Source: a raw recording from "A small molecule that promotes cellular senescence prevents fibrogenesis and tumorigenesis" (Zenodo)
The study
The authors test what ONG41008 does to pathogenic lung myofibroblasts and to tumour cell lines, using live imaging among other assays.

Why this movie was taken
The record does not say. It is one of two movies described, from separate experiments; neither is labelled as drug-treated and neither is the other's control. It shows live diseased human lung fibroblasts (DHLF, from idiopathic pulmonary fibrosis) cultured with TGF-beta at 5 ng/ml. No other treatment is named, so the study's drugs are inferred to be absent. TGF-beta was probably added before the first frame; the delay is unknown. Greyscale transmitted light, probably phase contrast; no fluorescent marker; one field in one panel. 48 frames, about 1.05 µm per pixel, field about 1.26 mm wide. Timing is uncertain: the label says 48 h (about 1 h per frame), the paper gives one image every 30 min (23.5 h in all). Limits: made from a compressed, downsized MP4, text and scale bar cropped off, not registered. A brightness jump and small field shift after the first frame, uneven illumination, flicker and softening focus are taken as imaging artefacts.
Question the movie can be used to ask: do the shape, alignment, density, movement, division or survival of these fibroblasts change during the recording, or stay the same?

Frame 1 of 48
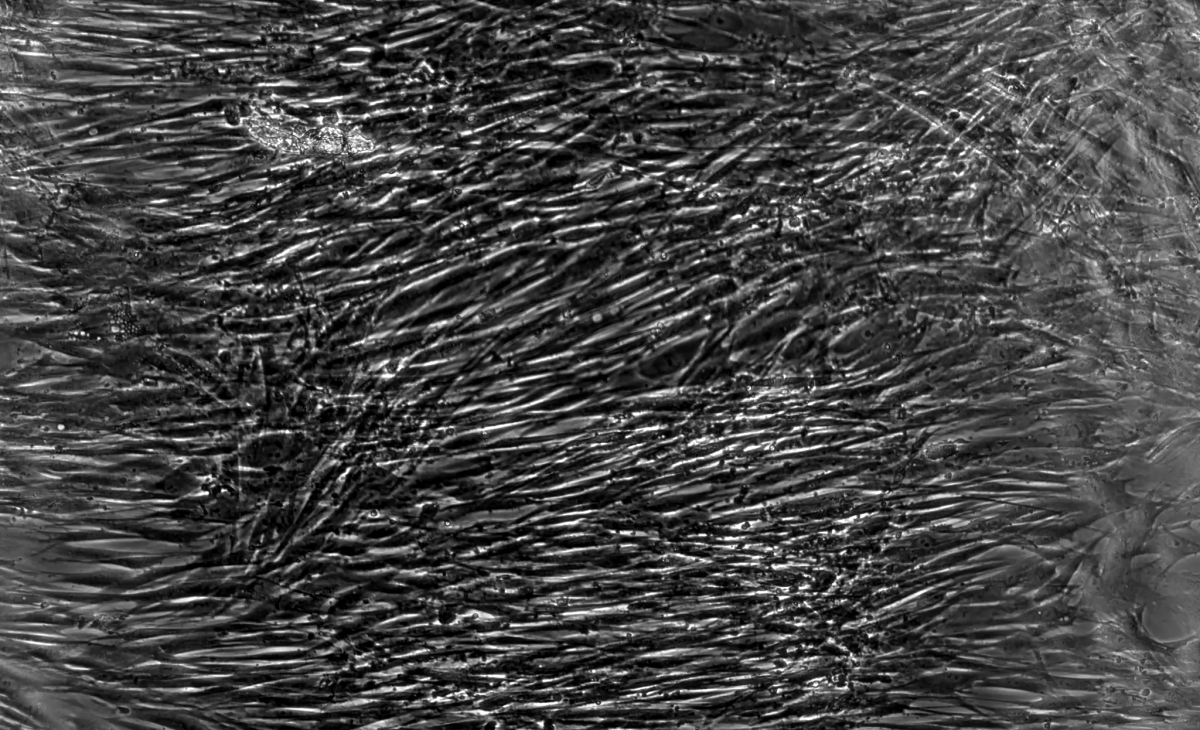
These lung fibroblasts from a patient with idiopathic pulmonary fibrosis already form a crowded, ordered sheet, with spindle-shaped cells packed side by side and sharing a long axis across most of the culture. Fibroblasts at this density usually align because elongated, motile cells that collide steer along one another. Where differently oriented domains meet, the order breaks down: a steep bundle cuts across its neighbours on the left side, and thin, straight processes or fibres cross at the upper right, so cells probably overlap in more than one layer there. Towards the right edge the cells look broader and flatter, although uneven illumination lowers contrast there.

In other work, TGF-beta acts through its receptors and SMAD2/3 to drive fibroblasts towards myofibroblasts, which build α-smooth-muscle-actin stress fibres, pull on their surroundings and deposit collagen. Unlabelled transmitted light shows none of these molecules, so the elongated shape fits that state but does not prove it; crowding alone could produce it.

One granular, highly refractile patch at the upper left may be a degenerating cell or cell remains. Rounded, dividing cells are not obvious. The recording can now test whether this sheet keeps moving, reorients, thickens, contracts or loses cells.

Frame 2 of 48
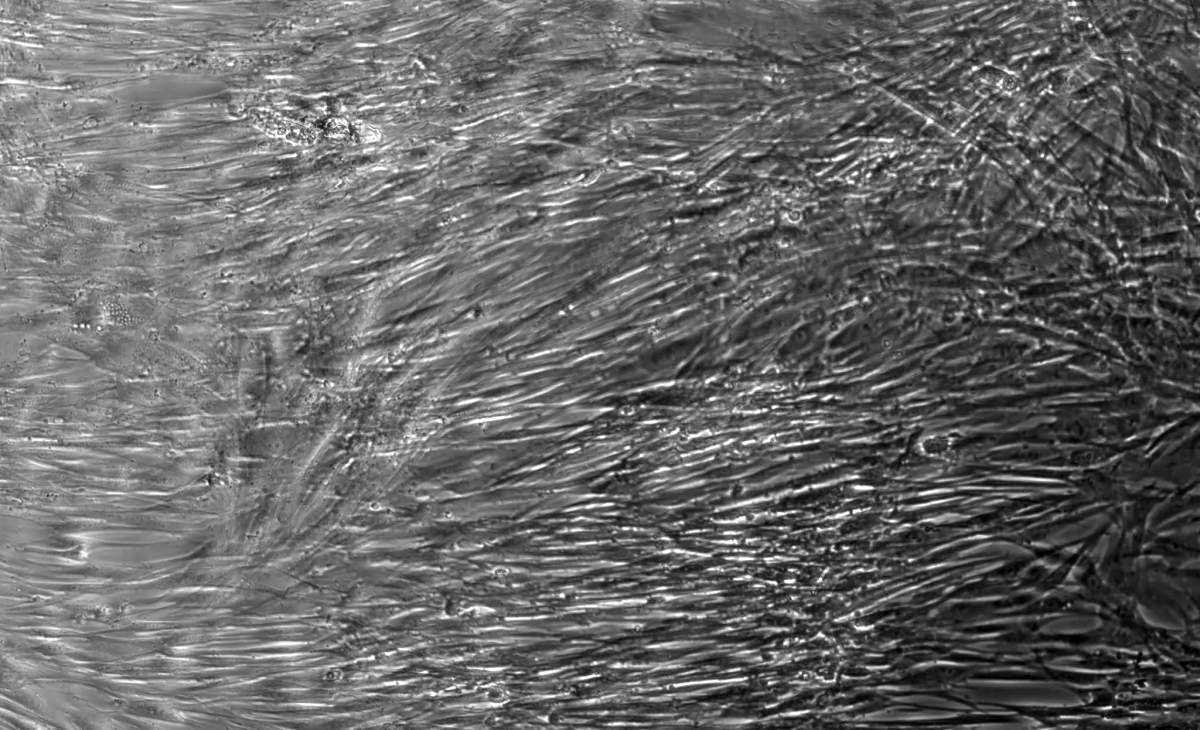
The fibroblast sheet keeps its architecture over this interval: the cells remain packed along the same shared axis, and the steep bundle still cuts across its neighbours on the left. Firm contacts and crowding probably hold the cells in these lanes. The lighting jump and small field shift prevent a reading of fine movement or contraction.

Better contrast at the right corrects the earlier note: many cells there are slender and cross at several angles, so the apparent broadening was largely poor contrast. Smooth, lens-shaped areas between cells at the lower right could be thinly spread cells or openings in the sheet. Some were already present, so they are not evidence of new retraction.

Two granular bodies look more compact: the patch at the upper left, and a small one within the aligned cells at the right, now dark-centred with a refractile rim. Both could be degenerating cells, although changed optics could contribute. I see no clear division or widespread cell loss.

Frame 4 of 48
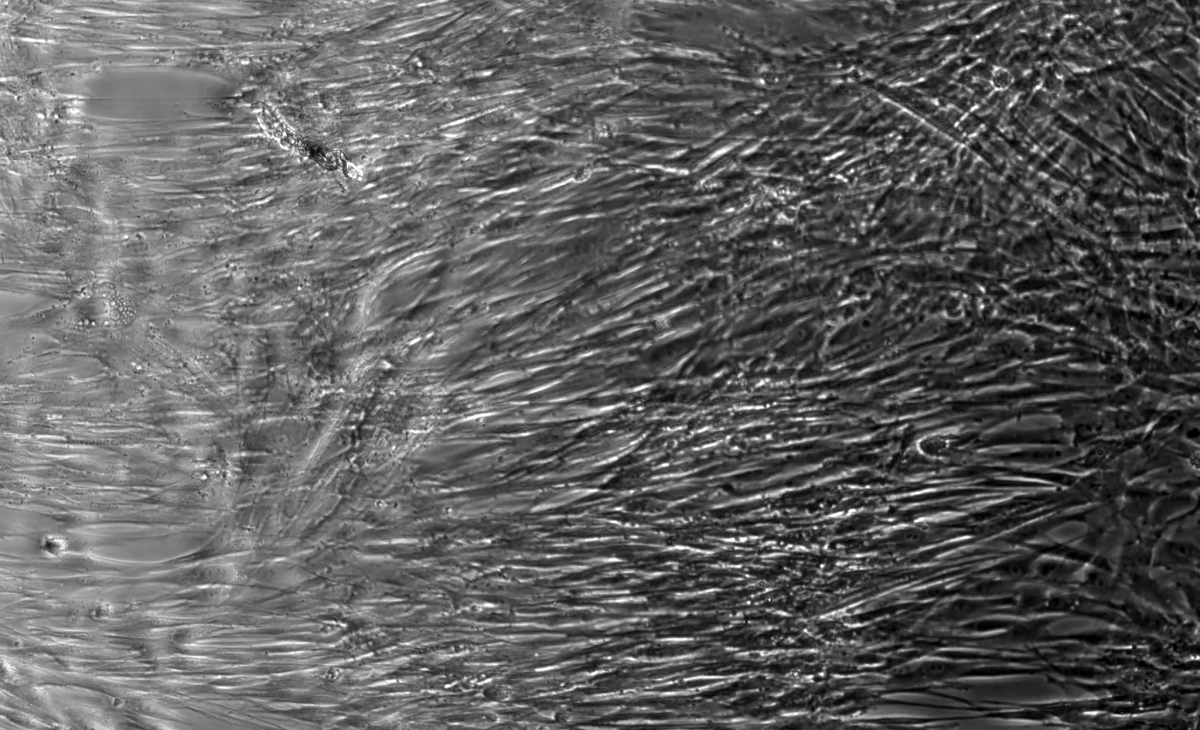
The fibroblast sheet is starting to part locally while its overall alignment holds. At the upper left, a smooth area widens over both intervals to roughly 155 by 55 µm, as the cells along its sides move apart. The smooth area at the lower right also enlarges, and another becomes distinct beside the dark-centred body among the aligned cells on the right. This steady growth favours openings in the cell layer over thinly spread cells, although a very flat cell could still line them. Meanwhile the lanes slide along their own axis: the lowest ones move about 3.7 µm per frame relative to the uppermost. The openings lie along that shared axis, so neighbours probably separate side to side where lateral contacts are weakest. Actomyosin tension could pull them apart, but sliding and ordinary migration could too.

The granular patch beside the upper-left opening narrows and swings from near-horizontal to oblique, suggesting that it is loosely held or tugged by its neighbours. At the lower left, a body becomes compact and dark-centred at the end of another smooth area, perhaps a retracting or dying cell. I see no clear division.

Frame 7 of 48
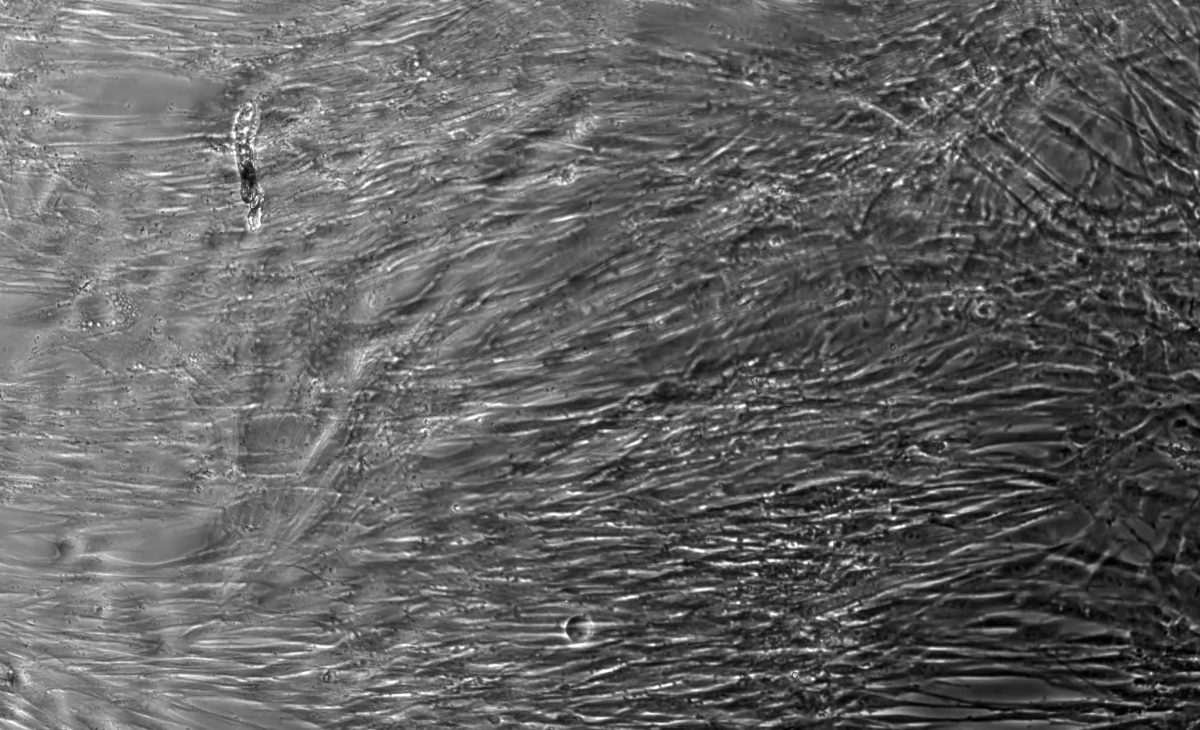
The sheet's remodelling shifts to the borders between differently oriented cells. At the upper right, where cells cross, they part and bow around a widening smooth area, while the long, straight strands beside it lose their continuity. Beside the steep bundle on the left, another opening becomes better defined. Cells pulling in different directions would probably load such junctions most, though migration could also open them. The earlier upper-left and lower-right openings have stopped widening, so the sheet is not retracting as a whole.

The granular patch beside the upper-left opening swings rapidly past vertical in one interval, then holds and turns partly back, around a nearly fixed upper end. It is probably a dead cell mass or remnant tethered at that end. A swing followed by a steady position could come from neighbours pulling or sliding past as readily as from moving fluid, so it cannot be read as a measure of either.

A round, refractile body about 25 µm across appears among the aligned lower cells and stays there. It could be a cell rounding for mitosis, a dying cell or one that settled from the medium; no daughter cells are visible.

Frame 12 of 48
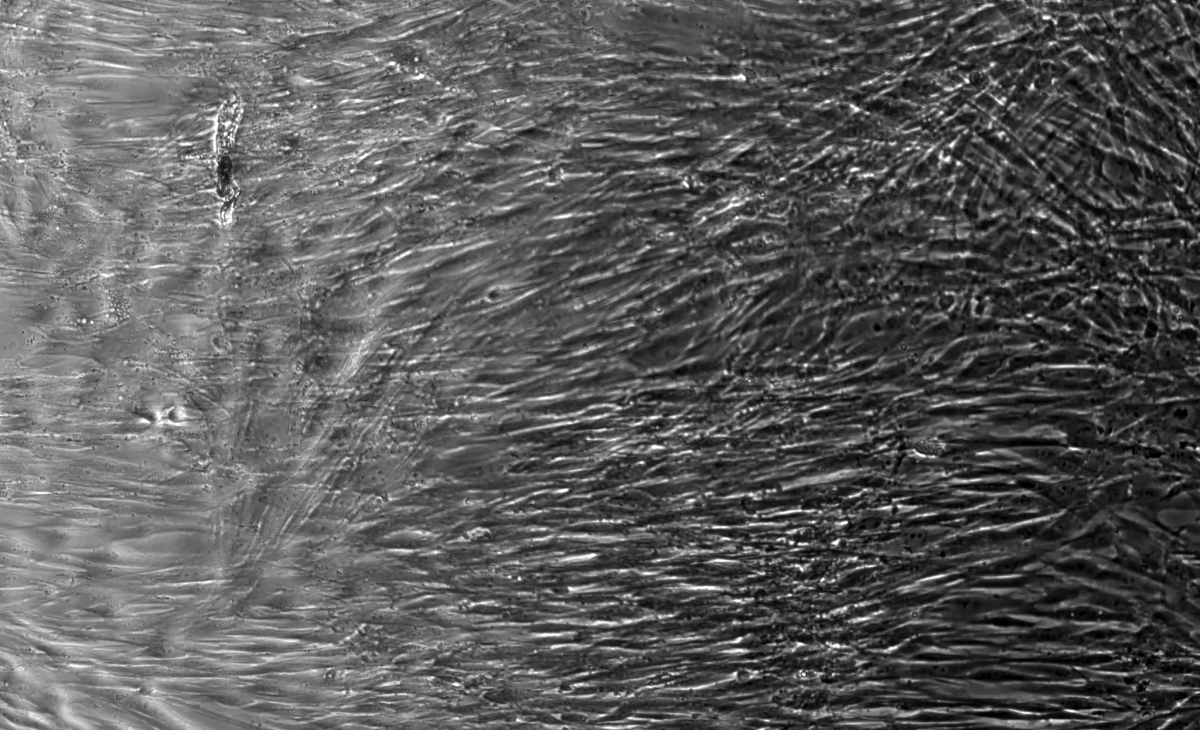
The sheet is now closing its openings, so the earlier parting was local and reversible, not the start of general retraction. The lower-left opening narrows step by step as cells draw in along its sides. The lower-right one is lost among slender cells, crossing processes fill much of the upper-right one, and the one beside the steep bundle fades. Cells probably crawl or spread into the free space, though a focus change could exaggerate the filling.

One cell on the left, above the lower-left opening, probably divides. It rounds into a compact, refractile body, and one frame later two bodies lie side by side along the neighbours' shared axis. Mitosis fits this speed and pairing, but a fragmenting, dying cell could look similar; respreading of both would settle it.

The round body among the lower cells vanished within one frame without visible daughters, so it was probably loosely settled. The dark-centred lower-left body also disappears without visible remains, which weakens the case that it was dying. Overall alignment persists.

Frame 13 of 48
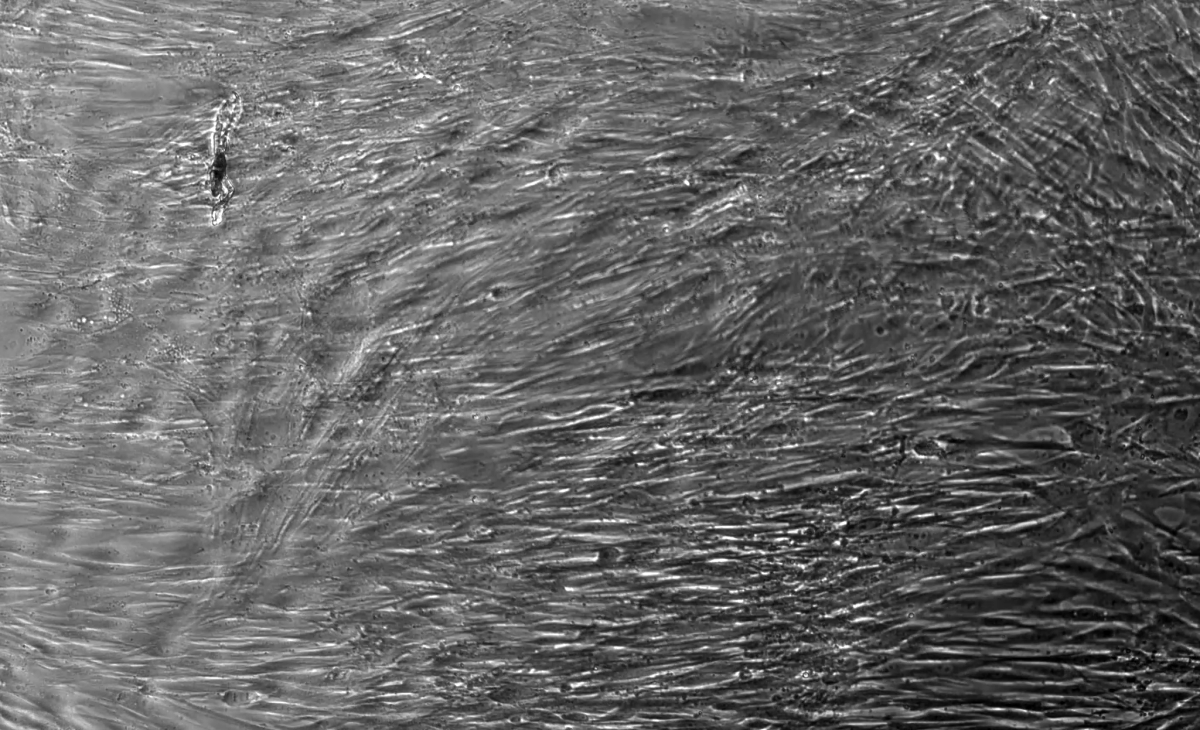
The probable division on the left now looks stronger. The two refractile bodies are gone after a single interval, and slender, flattened cell outlines run along the neighbours' shared axis where they lay, with no obvious fragments. Daughter fibroblasts that re-adhere and spread as they leave mitosis would do this, flattening back into the lane their neighbours define. I cannot trace each body to a particular new cell, however, so detachment of a dying pair remains possible. If it was a division, at least some cells in this crowded, TGF-beta-exposed culture still cycle; one event gives no rate.

The lower-left opening shrinks further to a narrow, blurred strip, continuing the closure by neighbouring cells. At the right edge, small lens-shaped areas are outlined again, so the lower-right opening may not have filled completely; the lighting also changed, which leaves that unsettled. The steep bundle and overall alignment persist, and the tethered granular patch barely turns.

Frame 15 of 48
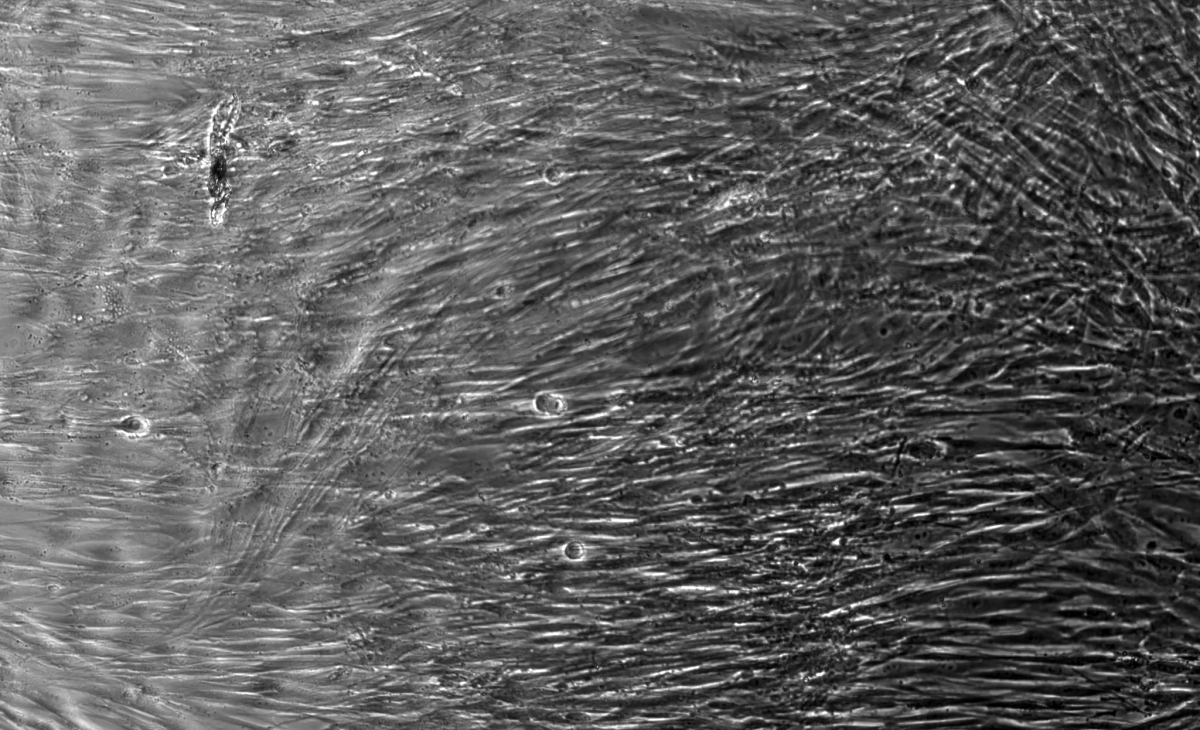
Several cells in the sheet probably round up at nearly the same time, while the rest keep their alignment. Three refractile bodies, roughly 25-35 µm across, are fully rounded in the latest frame: one in the left-hand lanes, one near the centre and one among the lower cells. The left one thickens over both intervals from a dark lens in its lane to a round body with tapering ends, so a resident cell drew in. The central one lies where a faint, lens-shaped outline lay one frame before, which points the same way. The lower one has no outline at its exact spot, though a dark oval farther along its lane is gone once it appears, so it could be that cell or one that settled. Mitosis would do this, as cortical tension rises and focal adhesions are dismantled [PMC7423972]. Dying cells also round. Paired daughters followed by respreading would decide it; none are visible yet.

At the right edge, slender cells now obscure the lens-shaped areas outlined before, which fits continued filling, although contrast has changed again. The steep bundle and the tethered patch stay in place, so I see no sheet-wide contraction or loss of cells.

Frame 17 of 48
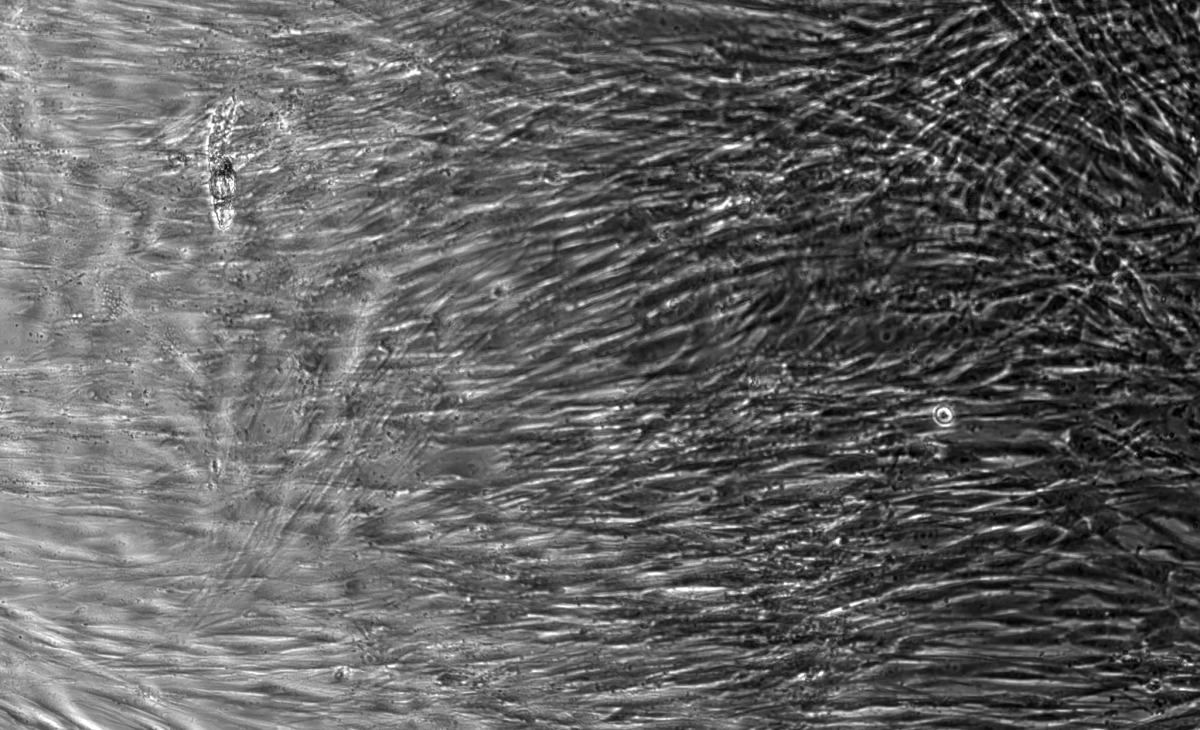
The sheet itself holds steady, and the apparent wave of cell rounding has passed. All three refractile bodies are gone after one interval, with no paired daughters and no gap left behind. Slender outlines lie where the left-hand body was, and a dim, flattened oval briefly marks the central site. Both bodies formed from cells already lying in those lanes, so rounding and respreading fits them better than loose bodies drifting off together; mitosis can finish between frames. The lower body could still have been loose, and without visible daughters division is not shown.

One frame later a new round body, about 20 µm across, appears among the aligned cells on the right. An oval, dark-centred body some 35-40 µm away is still in its place, so the new body did not arise from it. The concentric rings suggest that the new one stands above the plane of focus, as either a rounded, attached cell or an arrival from the medium would.

Neighbouring lanes, the steep bundle and the crossing cells keep their order, so any loss stays local.

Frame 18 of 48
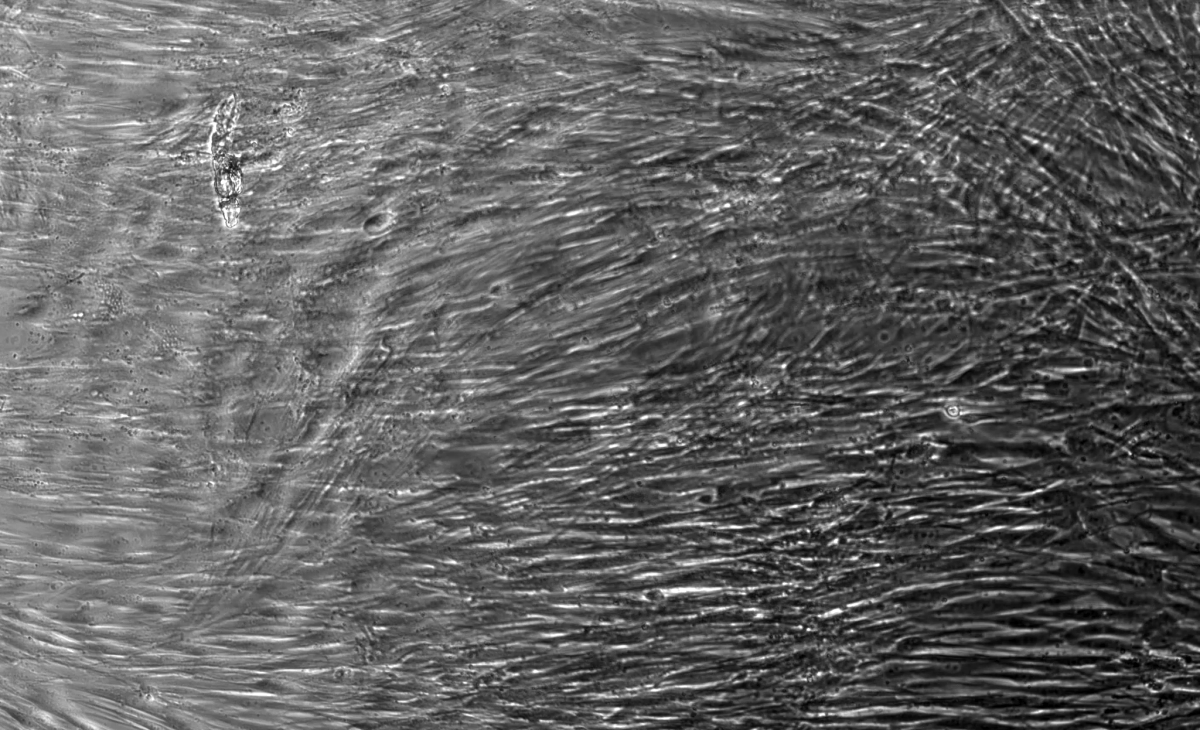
The fibroblast sheet keeps its organisation over this interval: the main lanes still curve around the steep bundle and cells still cross at the upper right, with no new opening or broad retraction. The bundle stands out more as a ridge, which could mean cells stacked in more than one layer, but the contrast changed across the whole field, so this is not evidence of new thickening.

The round body among the right-hand lanes persists, displaced by roughly 10 µm, with weaker rings and an apparent width nearer 13 µm. No pair of daughters appears. Its small size and sideways shift fit a loosely attached cell or remnant resting on the sheet better than a fibroblast in mitosis, although focus affects the apparent size.

A smooth, oval body about 25 µm long appears near the upper end of the steep bundle, tapering into its lane. A dark, slender lens lay in the same place one frame before, so a resident cell is probably drawing in, for mitosis or death, not settling from the medium.

